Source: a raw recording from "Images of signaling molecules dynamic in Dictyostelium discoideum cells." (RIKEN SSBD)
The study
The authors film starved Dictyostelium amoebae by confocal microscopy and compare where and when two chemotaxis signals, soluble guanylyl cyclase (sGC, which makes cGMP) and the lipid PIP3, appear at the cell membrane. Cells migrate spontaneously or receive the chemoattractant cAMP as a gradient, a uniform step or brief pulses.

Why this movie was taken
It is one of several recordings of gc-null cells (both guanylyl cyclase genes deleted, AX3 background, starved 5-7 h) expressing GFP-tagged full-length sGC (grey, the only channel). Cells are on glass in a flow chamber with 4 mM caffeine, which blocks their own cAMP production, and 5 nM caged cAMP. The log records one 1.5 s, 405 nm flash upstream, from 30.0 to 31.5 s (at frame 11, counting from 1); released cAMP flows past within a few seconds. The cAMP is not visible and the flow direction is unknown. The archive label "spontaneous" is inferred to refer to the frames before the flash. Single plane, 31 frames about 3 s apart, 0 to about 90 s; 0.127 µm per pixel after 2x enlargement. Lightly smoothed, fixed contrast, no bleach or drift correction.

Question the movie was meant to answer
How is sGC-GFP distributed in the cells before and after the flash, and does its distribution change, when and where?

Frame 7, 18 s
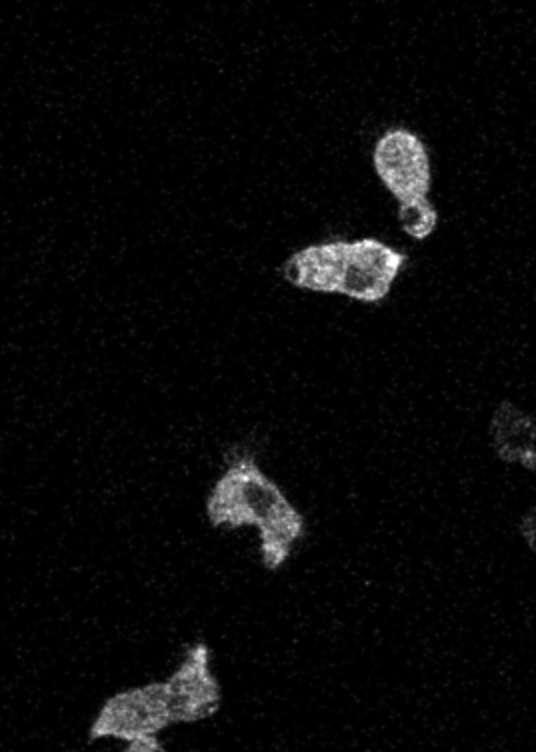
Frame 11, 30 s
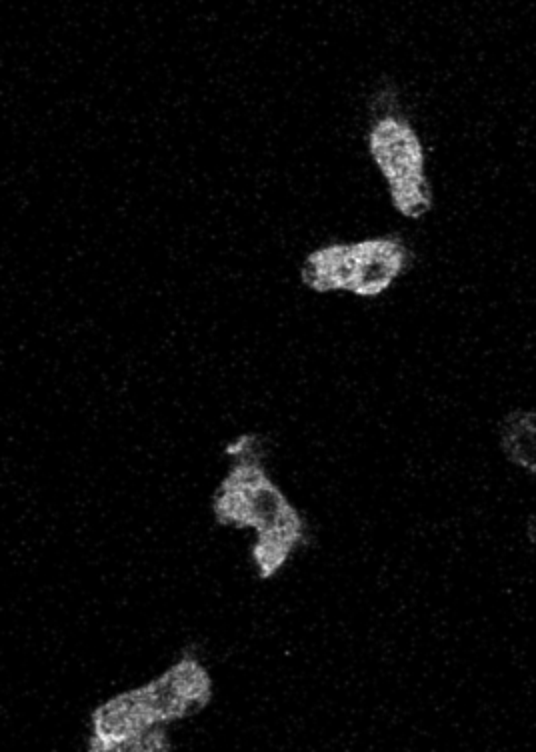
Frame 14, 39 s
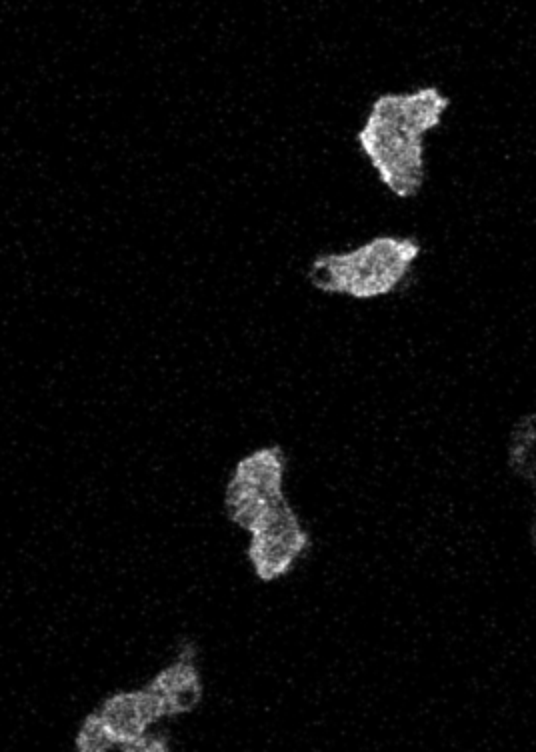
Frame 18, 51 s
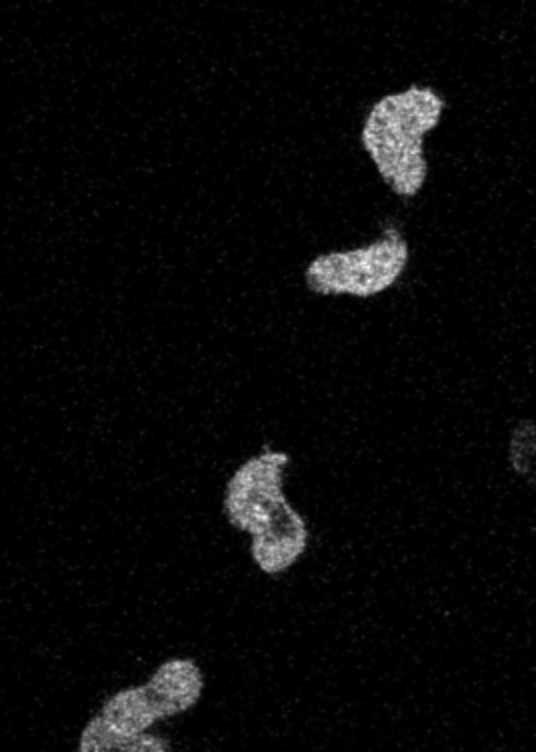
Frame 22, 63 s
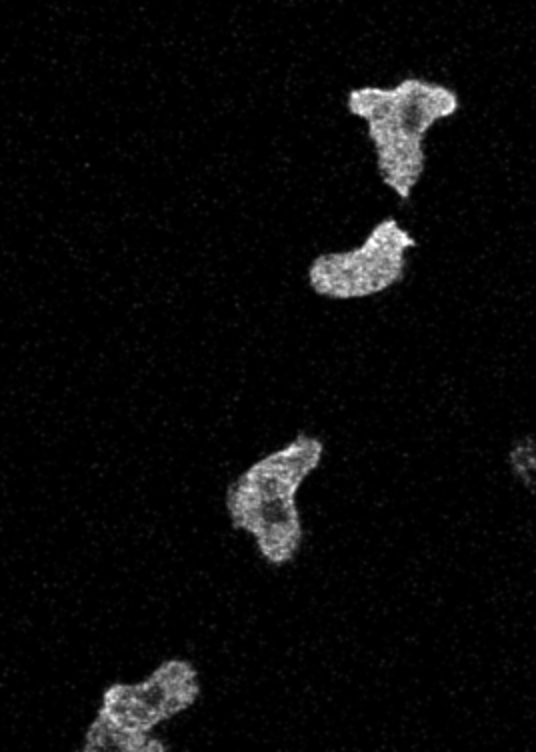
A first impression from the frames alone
Strongest post-flash sGC band forms on cortex that does not protrude, and reaches a retracting rear. Frames: sGC-GFP brightens at the flank apex at 36 s, lines the flank to the lower tip at 39 s, shrinks back to the apex by 42 s and leaves a small spot to 48 s. The flank hardly moves outward and the lower tip draws in between 36 and 39 s, while the new lobe is on the other side. Known: sGC binds actin-rich cortex, especially at leading edges. Inference: the pulse may open binding sites on cortex unrelated to a front. Growth from, and collapse to, one apex resembles an excitable patch more than a uniform response. A failed side pseudopod is another reading.

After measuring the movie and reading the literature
Bright flank belongs to a shared pulse response
In all ten amoebae measured, a signalling enzyme moved briefly towards the cell edge just after a pulse of attractant, and the bright flank in one cell is best read as an uneven part of that known response.

Two limits come first. No movie without a flash, volume marker, F-actin marker or z-stack exists here, so the trigger and the mechanism are untested. And one test went against the first reader: the flank is not still.

A starved amoeba given a short pulse of cAMP moves part of its soluble guanylyl cyclase from the cytosol towards the cortex. In the vertical cell, the left flank brightens from 0.90 to 1.73 times cytosol between frames 12 and 14 and is back to 0.98 at frame 16. The cell's rim gain, 1.62, beats all 18 of its non-flash windows, and its cytosol dims to 0.88 and recovers. So the band is real.

It is not a separate patch. The top and the new lobe are bright too, and 11 of 12 bearings rise more than 1.2x. The cell's lopsidedness at frame 14 ranks only fifth of its 31 frames. Nor is the flank plainly non-protruding: its half-maximum edge moves out about 1.0 um at the apex from frame 12 to 14 and then stops or slips back. A small aborted pseudopod, tilt or refocusing could do this. The retracting lower tip does gain signal, 0.58 to 0.98, so recruitment is not restricted to advancing edge.

The timing is shared. Mean rim rises from frame 12 to 14 in 10 of 10 cells in four movies and is lower by frames 16-18 in 10 of 10. This is the largest pooled change (+0.31). The count is weaker under stricter tests: 6 of 10 cells beat every non-flash window of their own, one of them barely; 4 do not; and only 3 of 10 show a nearly complete rim. A smaller rise, +0.11 in 9 of 10 cells, appears at frame 21 without a flash. The response is therefore common and synchronous, but uneven in size and extent. Bright rims on flanks and rears in two other movies were seen by eye and not edge-tracked.

Single planes were recorded, so no projection made the band. Area and summed signal jump as the cell enters focus by frame 13, but summed signal is flat (113 to 112) from 13 to 14, when the rim rises most.

The nearest paper opened, PMC10933043, already says sGC goes to the whole membrane after uniform cAMP, and that its response is excitable and F-actin dependent. The primary papers could not be read. Left as new is only the uneven shape in one cell, which faster three-dimensional imaging with a volume reference would have to explain.

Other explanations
1) Small or failed left pseudopod, about 30% as a contributor. For: apex edge moves out about 1.0 um from frame 12 to 14 and then stops or withdraws slightly. Against: the band extends down to a retracting tip, and the rim rises at 11 of 12 bearings. The reshaping may also be tilt or refocusing.
2) One excitable patch growing from and collapsing to an apex, about 10% as the main account. For: apex brightest first and last. Against: broad rise within one 3 s step; 3 s sampling cannot separate spreading from simultaneous rise. Published excitability of sGC fits both accounts.
3) Focus or volume change alone, about 5%. For: area and summed signal jump to frame 13. Against: rim rises most from 13 to 14 with summed signal 113 to 112, cytosol drops, and other cells share the timing.
4) Upstream-side bias, about 10% as a contributor. Directions in the four main-movie cells scatter (178, 8, -58, 175 degrees); flow direction unknown, so not excluded.
5) Light stress from the flash, under 5%; no control movie to test it.

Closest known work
PMC10933043 (opened), the nearest: sGC goes to the leading edge in migrating cells and to the whole cell membrane after uniform cAMP (citing Veltman 2005), with an excitable, F-actin-dependent response (citing Tanabe 2018). Same: transient recruitment not confined to a front. Differs: the passages read describe no one-sided band after a short pulse. Left as new: only the uneven shape in one cell.
PMC11988041 (opened): part of sGC is at the cortex, moves to the anterior cortex, and its N-terminus allows association with cortical F-actin. No pulse imaging in the passages read.
PMC545927, PMC1679688, PMC2265585: tried, not in the open collection, not read.
PMC8479871: seen in search only; curvature can pin excitable membrane waves. A lead, not a test.

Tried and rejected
My earlier wording of a nearly whole-rim response as general was dropped: only 3 of 10 cells reach 10 of 12 bearings. Calling the flank still was dropped after the half-maximum edge test. A common direction of the stronger side was not found in the main movie. The 'brick' cell of the 1.5 s movie was excluded because its mask merged with neighbours; its rim is plain by eye. The frames are single confocal planes with no projection; light smoothing and 2x or 3x enlargement blur the rim but cannot create a synchronous rise and fall.

